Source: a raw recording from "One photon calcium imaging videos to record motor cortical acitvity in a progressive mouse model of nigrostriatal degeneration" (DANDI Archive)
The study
MitoPark mice gradually lose nigrostriatal dopamine neurons, modelling progressive parkinsonism. They and control mice were imaged repeatedly at several ages in a reach-to-grasp task, to ask how primary motor cortex (M1) activity and skilled movement relate to declining striatal dopamine.

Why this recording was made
It is one of many in the collection, not chosen for its content, and may be uneventful. It shows control mouse ncb2746 at the 18-week age point, freely moving; reach times are not given. Excitatory neurons in M1 opposite the dominant paw express viral CaMKII-GCaMP6f (brighter when calcium rises); the file lists layer 5 corticospinal cells. A prism lens and head-mounted one-photon microscope view the cortex from the side. Left: fluorescence with out-of-focus glow; any vessels look dark. Right: same field, local dF/F minus its 25 px blur, so field-wide changes are removed; zero is each pixel's 25th percentile; -0.7% is black, +8.4% white. Vessel edges can show with motion or width changes. Recorded at 20 Hz, 7 raw frames averaged per frame (0.35 s); 171 frames, 0 to 59.45 s of an excerpt. No motion or bleaching correction. Scale not recorded; orientation may be altered.

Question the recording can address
Where and when does local calcium activity change in this field over about one minute?

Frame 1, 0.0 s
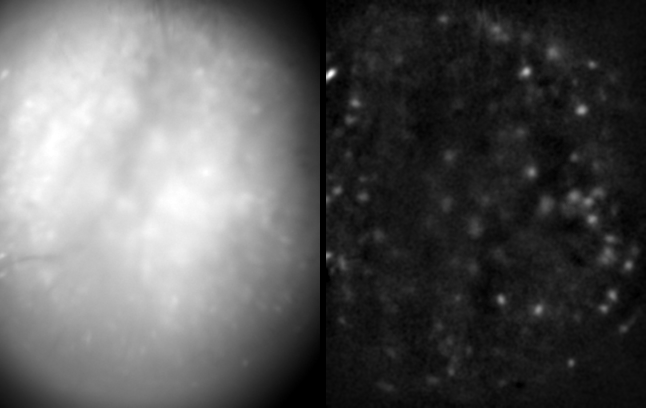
Excitatory neurons of primary motor cortex, opposite the paw this control mouse prefers, are being watched through a prism while it moves freely. The file lists layer 5 corticospinal cells, whose axons carry motor commands to the spinal cord, though the CaMKII promoter alone would not restrict GCaMP6f to them. When such a neuron fires, voltage-gated channels admit calcium, GCaMP6f brightens within a fraction of a second, then dims over roughly a second as calcium is cleared, so a burst outlasts its spikes. Dopamine loss in MitoPark mice is thought to disturb this output; this animal, with its dopamine neurons intact, shows the reference state.

At this moment a sparse subset of the population already holds calcium above its own low baseline: a few dozen compact, probably somatic spots stand out in local dF/F, including a loose group along one flank and scattered single cells, while the tissue between them stays near zero. The softer spots are probably cells out of focus. In the raw view, overlapping glow from labelled cells and neuropil hides most of these neurons, and the shadowy bands are probably vessels. One frame cannot say whether calcium is rising or falling, nor whether the mouse is reaching.

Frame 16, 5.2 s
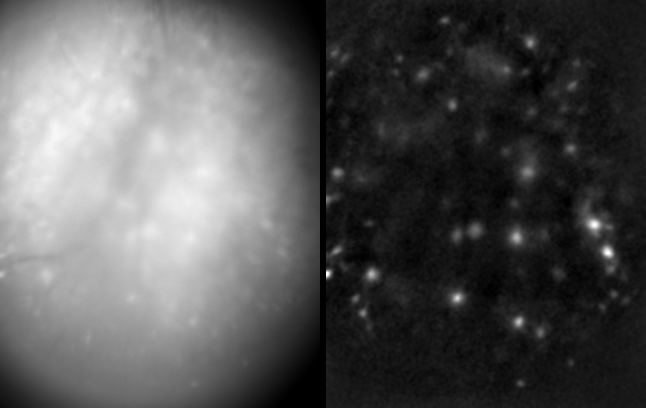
Activity passes from one sparse set of neurons to another, with no single wave or field-wide burst among the local signals. The loose flank group fades over the first few seconds. Two cells on its lower side, one within the group and one nearer the centre of the field, peak between 1.4 and 1.8 s and then dim gradually, while another brightens by 2.8 s and is clearly fading by 5.2 s. A neighbouring pair in the centre builds up to about 4.2 s, and then two flank cells, at or very near spots active at the start, rise sharply in about a second.

Quick rises suggest bursts of spikes opening calcium channels. The fading cells fall along smooth curves, losing half their signal in about a second and the rest over several more. That is slower than isolated GCaMP6f transients in other neurons (half-decay near 0.3 s after five spikes in hippocampal cells, PMC5138832), so either a few spikes continued or these cells clear calcium slowly; the trace cannot separate the two. Neighbours peaking at different times suggests different synaptic drive to each, perhaps tied to successive phases of behaviour, although no movement record is available here. Faint streaks along the vessel around 1.7 to 4.2 s more likely reflect motion or vessel width than neuronal calcium.

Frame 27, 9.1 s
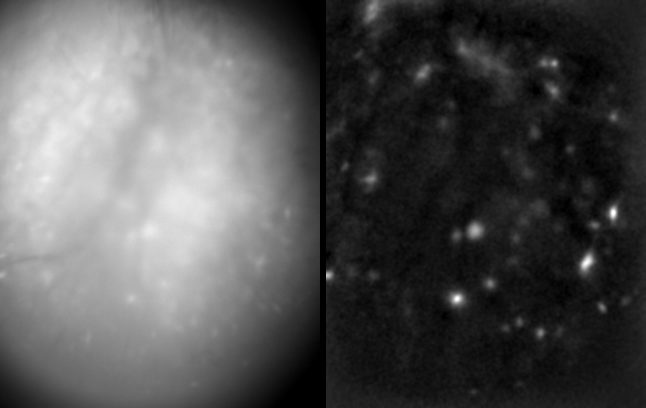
Activity keeps moving between individual neurons, and close neighbours fire on separate schedules. Of the two flank cells that rose last, one peaks near 5.9 to 6.3 s and the other dims from 5.6 s; both are weak by 9.1 s, while two different cells beside them brighten from about 8.0 to 8.4 s. The central pair shows the same independence: one member brightens at 5.9 s and again at 8.4 s, while its partner dims, then peaks near 7.7 s. Shared glow, motion or a focus shift would tend to change both together, so these probably reflect separate bursts driven by different inputs.

A small lower cluster is strongest around 6.6 s, then fades over a few seconds, and a neuron near the opposite edge peaks near 7.7 s. One lower neuron climbs slowly throughout, probably through repeated firing, since a single GCaMP6f transient would have decayed. The diffuse elongated patch that strengthens again by 9.1 s could be out-of-focus neurons or neuropil, or vessel-related motion; it cannot be assigned to one cell.

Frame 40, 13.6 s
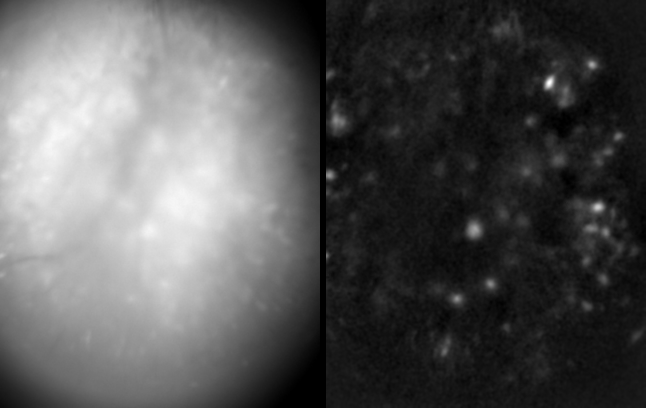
Activity now shifts from a few strongly active cells to a more clustered recruitment along the same flank. The two late-rising flank cells stay bright to about 9.8 s, then dim over the next few seconds. By 11.2 s several softer spots between the centre and the flank have brightened within about 0.7 s. Most then weaken at different rates, suggesting brief shared synaptic drive followed by separate firing. They are probably somewhat out-of-focus neurons. A focus shift could contribute, but the lower cells keep their places and sharpness.

Recruitment then moves on: one upper neuron climbs from 12.2 s to a peak near 12.9 s, and by 13.6 s a knot of small flank spots has brightened. The larger central cell peaks at 9.8 s, falls until 12.2 s and recovers by 12.9 s, consistent with a renewed burst. The persistently bright lower neuron gradually dims, probably as its repeated firing slows. The diffuse elongated patch also fades, its source still unresolved.

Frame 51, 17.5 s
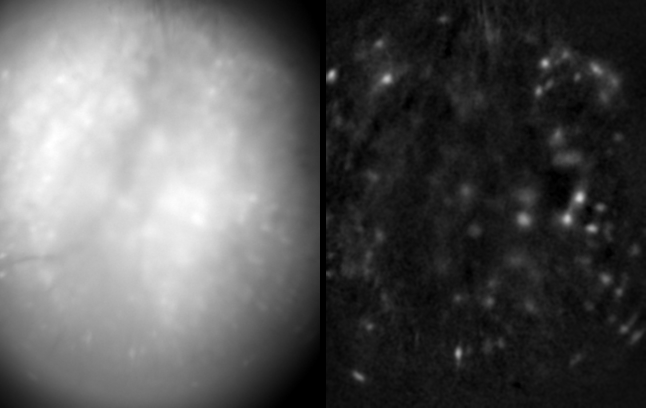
A tightly packed group of neurons at the upper end of the flank now becomes active almost together, the clearest local co-activation so far. One bright cell there at 13.6 s is joined within 0.7 s by many neighbours. The knot stays bright to about 15.0 s, then fades to scattered small spots by 16.8 s. Its members peak at slightly different times, mostly between 14.0 and 15.0 s, so shared input probably recruits them while individual firing continues separately; some spots and the haze between them could be dendrites or out-of-focus cells.

Activity lower on the flank hands over too. Two cells strong by 14.3 s dim in turn, the first from about 14.7 s and the second only after 15.4 s, while an adjacent pair rises to a peak near 17 s. A thin bright line links that pair, possibly a calcium-filled dendrite, though vessel-edge motion could produce it. The larger central cell brightens again at 15.0 s and then decays, its upper neighbour fades later, and a new cell closer to the flank brightens by 16.8 s.

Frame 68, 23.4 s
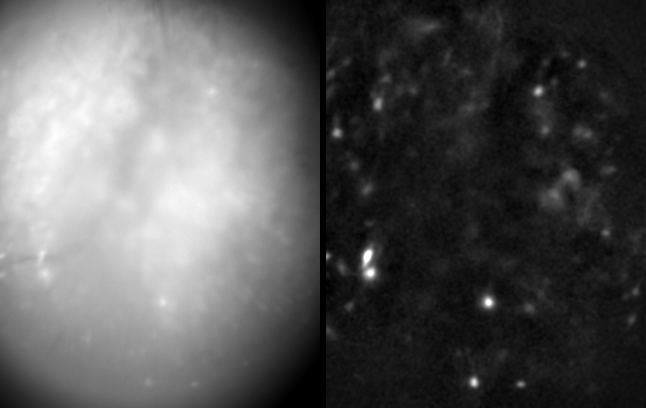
Activity narrows from many weakly active neurons to a few strongly active ones, and shifts away from the middle of the flank toward its upper end, then the lower field and the opposite edge. The linked flank pair dims within about a second, its connecting line fading too, which fits a dendrite without excluding motion. Softer, probably out-of-focus cells beside it brighten by 18.5 s and fade by 22.4 s. One neighbour follows its own course, bright at 19.6 s, weaker at 21.3 s and bright again at 22.4 s, suggesting a second burst. At the flank's upper end two cells take turns: one bursts to a peak near 19.9 s, when it is the strongest local signal, and another peaks near 22.8 s.

Near the thin vessel at the opposite edge, an elongated neuron climbs steadily for about five seconds, from near 18 s until about 23 s; a round neighbour joins it only in the last second and strongly by 23.4 s. Both also stand out in the raw view, favouring calcium over a vessel-edge effect. A lower central cell climbs over the same seconds and stays bright from 20.3 s, probably through sustained firing, and another near the bottom is bright by 23.4 s. Streaky texture around 19.6 s suggests motion, so faint spots there are less certain.

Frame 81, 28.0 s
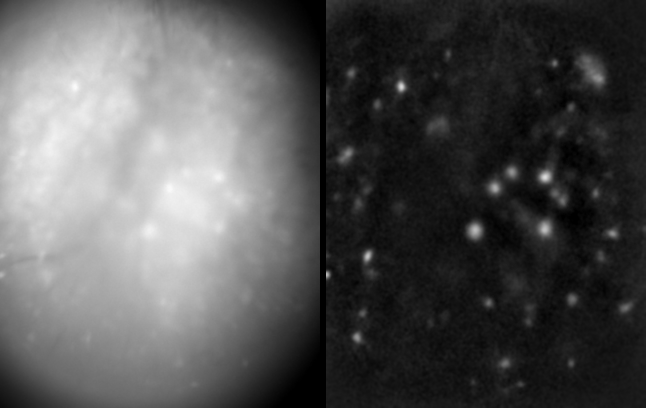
Activity moves from the edge pair, by way of a brief flank burst, into the centre of the field, where neurons are recruited in steps. The elongated edge neuron passes its peak first and its round partner peaks near 23.8 s. The round one then fades almost completely while the elongated one stays moderately bright, so their shared burst ends separately. The lower central and bottom cells also dim as their firing slows or stops. Two soft flank cells flare together near 24.5 to 24.8 s and fade over the next two seconds at different rates.

In the centre, a large round neuron and softer neighbours are faint at 25.9 s and climb for about 1.5 s, suggesting sustained firing; two of the neighbours peak near 27.3 to 27.6 s and dim slightly. Two flank-side cells become strong only by 28.0 s. The raw view shows several of these cells, supporting calcium rises. Staggered onsets suggest shared drive reaching cells with different inputs or thresholds, though no movement record is available to test this.

An upper central cell lights at 24.8 s with a thin process, probably a dendrite, then dims alongside its close neighbour. The dark gaps between cells may come from background subtraction and do not show inhibition.

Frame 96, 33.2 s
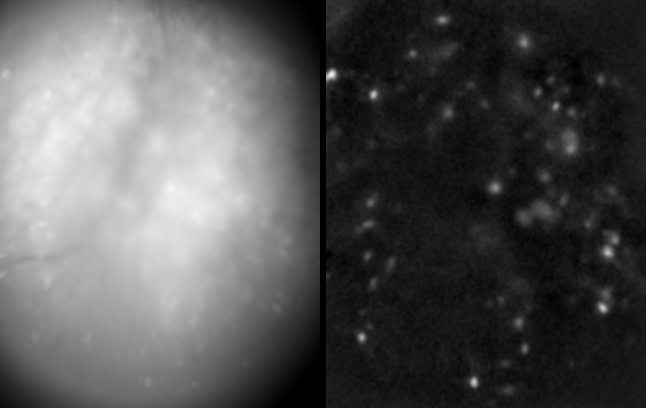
Activity spreads from the centre toward the upper field, then narrows again as different cells take over. The upper flank-side cell fires hardest at 28.7 s, with a thin process running from its soma toward a small bright spot. The process is probably a calcium-filled dendrite, though overlapping cells or vessel motion could mimic it. The spot then surges on its own, as bright as the soma by 29.4 s just as the line disappears, so it is more likely a second neuron than the tip of the process. By 29.7 s diffuse haze fills the space between them, possibly out-of-focus dendrites or neuropil, and both cells dim by 30.8 s.

Their central neighbours hand over: the large round neuron fades as a nearby cell, faint at 28.7 s, is bright at 30.8 to 31.5 s. One of the paired cells above it brightens while its partner weakens, again pointing to cell-specific drive.

A top-field neuron climbs to a peak near 31.5 s, alongside small cells at the flank's upper end, suggesting brief shared recruitment; all weaken by 33.2 s. On the outer flank, a strong cell then dims and one just below brightens, while a bottom cell becomes active.

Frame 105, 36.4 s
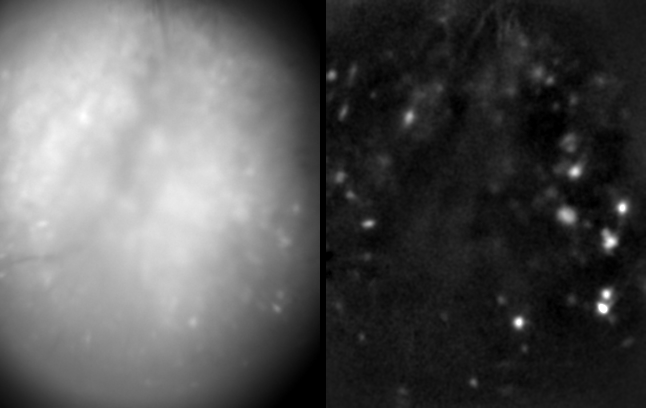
A sparse set of neurons along the flank is recruited almost together, while the softer central cells fall quiet. The two blurred central neurons fade by 34.3 s. Nearer the flank, a large round cell is faint at 35.0 s, peaks at 35.7 s and has begun to dim by 36.4 s. This fast rise fits a spike burst driving calcium in faster than the cell can clear it.

Its neighbours start at different times. In the lower flank pair, both cells had fired by 33.9 s; the upper then climbs again from about 34.6 s to a peak at 35.7 s, and its partner surges after 35.0 s to peak near 36.4 s. The cluster on the outer flank peaks near 36.0 s, while the outer flank cell above it is still strengthening at 36.4 s. This again suggests shared excitation with cell-specific timing, and several of these cells also stand out in the raw view.

Elsewhere, a lower neuron on the flank side of centre builds gradually as the bottom cell fades, a cell near the opposite edge peaks around 34.6 s, and an upper neuron on that side lights only by 36.0 to 36.4 s. Streaks at the top vessels indicate motion, making faint spots there less certain.

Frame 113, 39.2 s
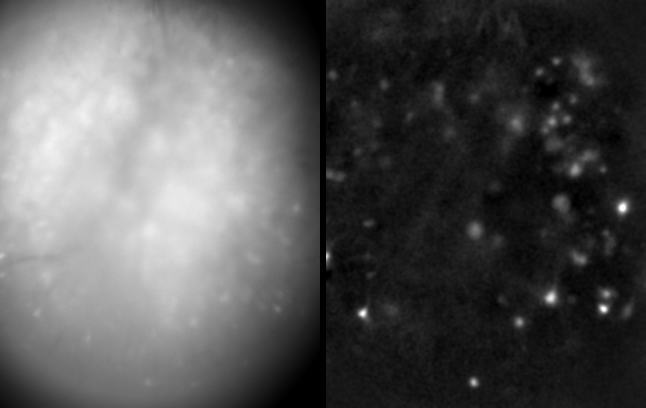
Activity leaves the strongly active flank cells and spreads into many weaker ones at the flank's upper end, while single neurons fire lower down. The cluster on the outer flank fades from about 36.7 s. The upper cell of the lower flank pair and the climbing lower neuron dim over the next seconds, but the pair's lower cell stays strong until about 38.8 s and the outer flank cell throughout, probably through continued firing. One upper-flank neuron bursts early, peaking at 37.1 s; small spots then appear beside it by 38.1 s and form a knot by 38.8 s, suggesting shared drive to neighbouring cells or their dendrites.

Two close handovers show cell-specific timing. The large round neuron dims as one touching it peaks around 37.8 to 38.1 s; their overlap at 37.4 s argues against one cell shifting. In the centre, a soft cell peaks near 38.1 s, then fades as its neighbour rises.

The bottom cell peaks around 38.1 s. Two other lower neurons, far apart, light by 38.8 s and strengthen by 39.2 s, each with a faint process, possibly a calcium-filled dendrite.

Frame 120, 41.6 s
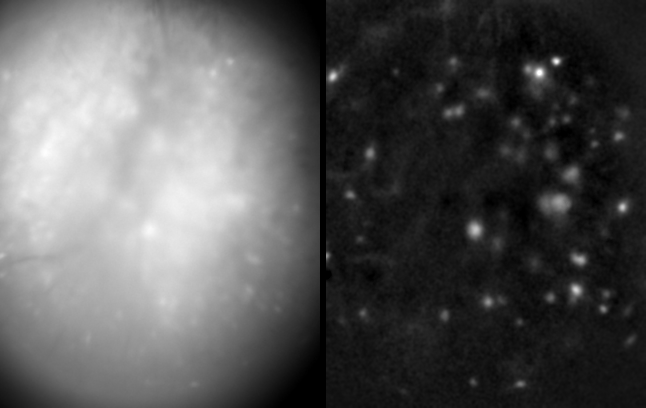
Activity leaves the knot at the upper flank and the previously firing lower neurons, and moves to individual cells spread across the field. The knot thins by 40.6 s, while the two lower neurons with faint processes and the bottom cell dim. The outer flank cell also weakens but stays lit, so its firing has probably slowed rather than stopped.

The new bursts start one after another. A tight upper central pair brightens together by 40.6 s, then fades within a second, suggesting brief common drive. The round flank neuron that took over at 37.8 s fires again, strong by 40.2 to 40.6 s; a third cell, touching its other side, joins only at 41.6 s. Because these two are bright side by side, they are probably two neurons with separate timing. The soft central cell dims until about 40.2 s, then climbs steadily, indicating a renewed burst.

At the top of the flank, one cell brightens by 40.6 s and its neighbour surges by 41.3 s; both stand out in the raw view, favouring calcium despite vessel streaks then. Cells near the opposite edge and one low on the flank also light by 41.6 s.

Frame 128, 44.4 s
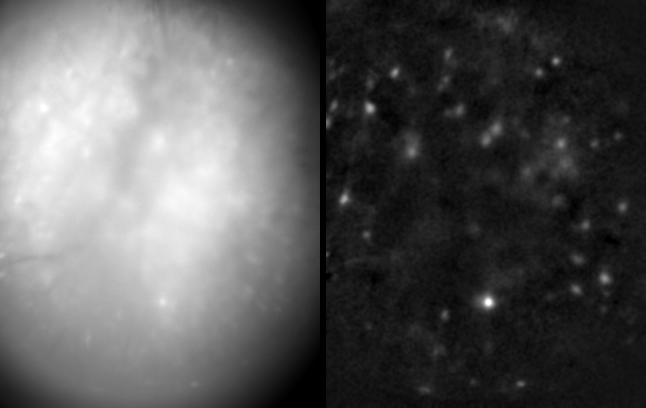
Activity leaves the large flank neurons and the soft central cell, and moves to a central pair, one lower neuron and then the edge opposite the flank. The soft central cell dims over about 2.5 s and the touching flank pair fades by 44.1 s, so their bursts have ended or slowed sharply. One new flank neuron, lower down, fires as they fade: it is bright from 42.3 s and peaks near 43.4 s.

A different tight pair, absent at 42.0 s, lights by 42.7 s; its lower member peaks near 43.4 s and its upper one near 43.8 s. The lower member also dims first, which fits common drive with separate firing. Streaks show motion then, but the pair also stands out in the raw view, favouring calcium.

The lower central neuron climbs throughout, becoming the brightest local signal by 44.4 s. Because cleared calcium would let GCaMP6f dim, it probably keeps firing, either faster and faster or steadily enough for calcium to accumulate. Near the opposite edge, several separated cells brighten by 44.1 to 44.4 s. Haze spreads along the upper flank, possibly from out-of-focus neurons or neuropil.

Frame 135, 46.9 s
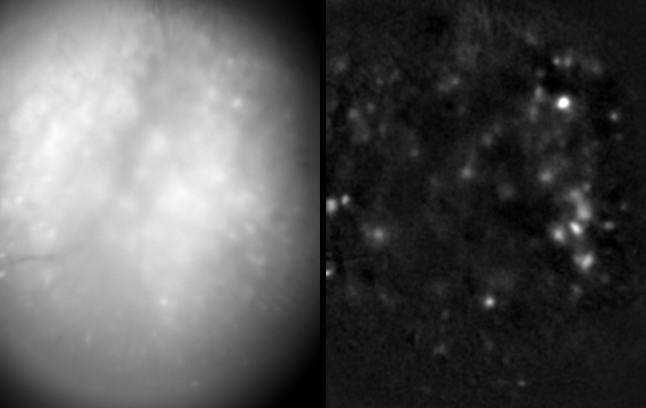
Activity swings back from the opposite edge to the flank, where many neurons are recruited within about a second. A small cell near the flank's upper end peaks around 45.1 to 45.5 s and a close neighbour joins by 46.2 s. Just below them, a neuron not evident at 45.5 s climbs steeply to become the strongest local signal by 46.9 s. It also stands out in the raw view, so a dense spike burst is more likely than the motion streaking seen around 46.2 to 46.5 s.

Lower on the flank, a cluster builds from about 46.2 s and is still strengthening, with unequal cells suggesting shared drive and individual firing.

Meanwhile the lower central neuron dims gradually as its firing slows, and the central pair and most upper cells near the opposite edge fade. One cell lower on that edge persists, joined by a neighbour by 46.5 s. A soft central cell lights only briefly, around 46.2 s.

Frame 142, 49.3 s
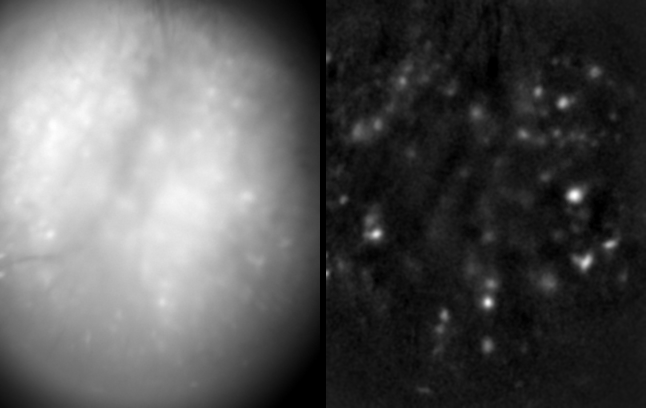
Shared recruitment on the flank resolves into the firing of a few neurons while new cells switch on in the lower field. Within the flank cluster, the uppermost cell climbs from a soft spot at 46.9 s to the strongest local signal by 48.3 s and stays bright, probably through sustained firing. Most cells just below it fade over the same period, which again fits common drive followed by separate firing. The lowest, forked signal persists, possibly two touching neurons, and a cell on its outer side brightens by 49.0 s.

The upper flank neuron dims from about 47.6 s, its burst ending gradually, while its neighbour peaks around 47.6 to 48.3 s.

Below, a lower cell and a small group beside it light by 48.3 s, and the lower central neuron recovers by 49.3 s, suggesting renewed firing. The lower opposite-edge neuron strengthens too, and its neighbour joins by 49.0 s. Streaks at the top vessels then suggest motion, so the faint upper spots and the row near the flank are less certain.

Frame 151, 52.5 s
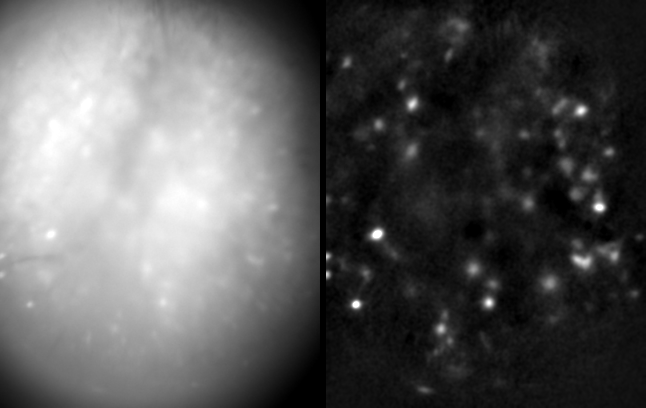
Activity passes between neighbouring flank neurons while a second set is recruited near the opposite edge. The flank cell that fired strongly at 49.3 s dims by 50.4 s, just as a smaller cell on its outer side, a couple of cell widths away, appears. That neighbour climbs for about 1.5 s to become the flank's brightest signal and stays bright to 52.5 s, probably through repeated firing. The first cell partly recovers around 51.4 s, then dims again; both are active at once with a dark gap between them, so these are two neurons. Softer cells above join from 50.4 s, and one farther up surges only between 51.8 and 52.5 s, suggesting shared excitation with separate timing.

Near the opposite edge, the lower neuron keeps strengthening after its neighbour fades. A cell below it appears by 51.1 s and climbs steadily; both stand out in the raw view, favouring calcium. Higher on that side, one neuron brightens by 50.4 s, then fades as its neighbour strengthens. The lower central neuron peaks near 50.8 s and begins a slow decline, while two other lower neurons, one between it and the centre and one toward the opposite edge, climb gradually. In the centre, a soft cell peaks near 50.8 s and then fades.

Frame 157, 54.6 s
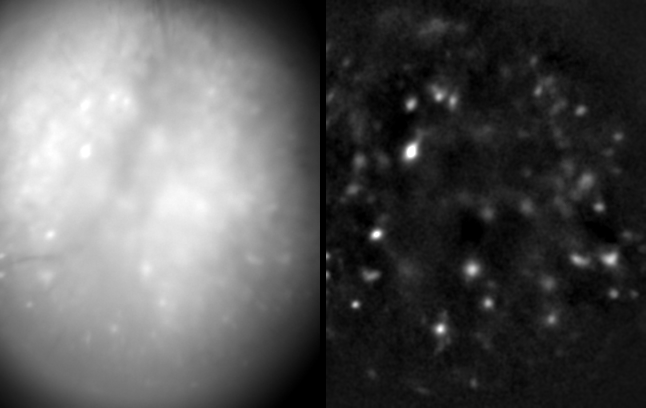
Activity leaves the strongest flank neurons and the lower opposite-edge cells and moves to neurons higher on the opposite side. There, a neuron that was soft and dimming until about 53.5 s climbs steeply from 53.9 s and is the strongest local signal by 54.6 s, while the neighbour above it fades. A short process extends from its soma, probably a dendrite filling with calcium during a dense spike burst. Nearby, one member of a tight pair lights by 53.5 s and the other follows by 54.2 s, suggesting common drive with separate onsets. The streak beside the first lies along the vessel and may be motion, but both cells later show in the raw view, favouring calcium.

The flank's brightest cell dims over about 1.5 s, while a cell beside the forked signal strengthens by 54.2 s. Both lower opposite-edge neurons weaken as their firing slows; a neighbour between them lights by 53.2 s, then dims. The lower central neuron also keeps declining. Two other lower neurons, one between it and the centre and one toward the opposite edge, instead strengthen gradually, consistent with continued firing. Lower neurons therefore follow separate time courses too.

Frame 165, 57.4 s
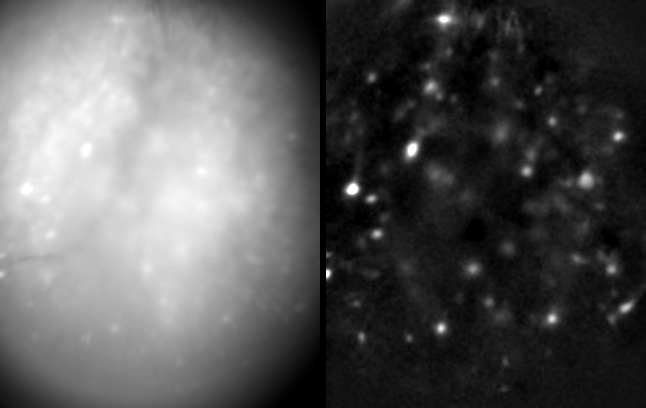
Activity moves in steps through the flank, then jumps to the opposite edge and the top of the field, while one neuron stays bright throughout. By 54.9 s, two soft, probably out-of-focus cells between centre and flank brighten together, suggesting brief shared drive, and fade over the next two seconds. The flank cell just above them surges by 55.6 s and dims only slowly. Two smaller cells nearer the centre follow, strongest around 56.3 to 56.7 s, and two outer flank cells fire at about the same time, so the recruitment is again staggered.

The upper opposite-side neuron with the short process stays bright to 57.4 s, with a second rise near 56.7 s, so it probably keeps spiking. The tight pair above it fades one cell at a time, the first by about 56 s and the second by about 57 s. Lower on that edge, a cell gives a moderate burst near 55.3 s, dips, then surges from 56.3 s and is intensely bright by 57.0 s. A top-field neuron lights by 57.0 s; both stand out in the raw view, favouring calcium despite streaks at the nearby vessels. The two lower neurons that had been climbing peak near 56.0 and 56.3 s and then dim, their firing probably slowing.

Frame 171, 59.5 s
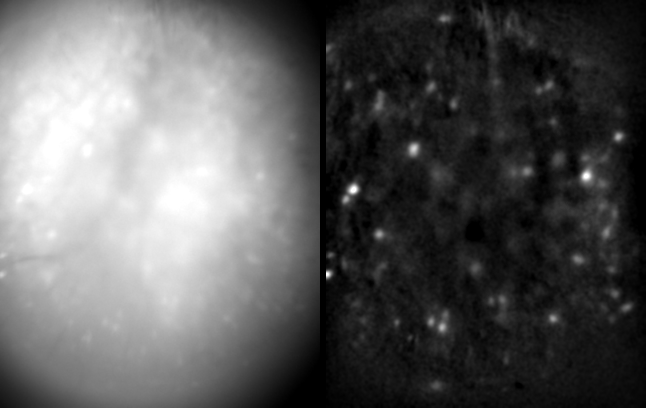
The strongest local bursts wind down as smaller groups switch on, while broad glow builds beneath them. The intensely bright opposite-edge neuron dims in steps, and a cell touching it lights by 59.1 to 59.5 s. Both are visible together, so this is a second neuron rather than a shifted soma. The upper opposite-side neuron also dims gradually, suggesting its sustained firing is slowing, and the top-field neuron fades sooner.

On the flank, a compact bright signal takes over from the soft cell between about 57.7 and 58.8 s and stays bright. Its peak lies about half a cell width above the soft cell's, far more than the field moved, so it is probably a smaller, overlapping neuron firing as the first dims. Small cells below it appear by 59.5 s, as do two beside the lower neuron and a tight upper pair, mostly from 59.1 s.

The raw glow brightens almost evenly over the field, by about 3% in the last 0.7 s. It may reflect neuropil and out-of-focus neurons becoming active together, but blood-volume or focus changes could also cause it. The line along the upper vessel, strongest around 58.4 to 58.8 s, more likely reflects motion or vessel width.

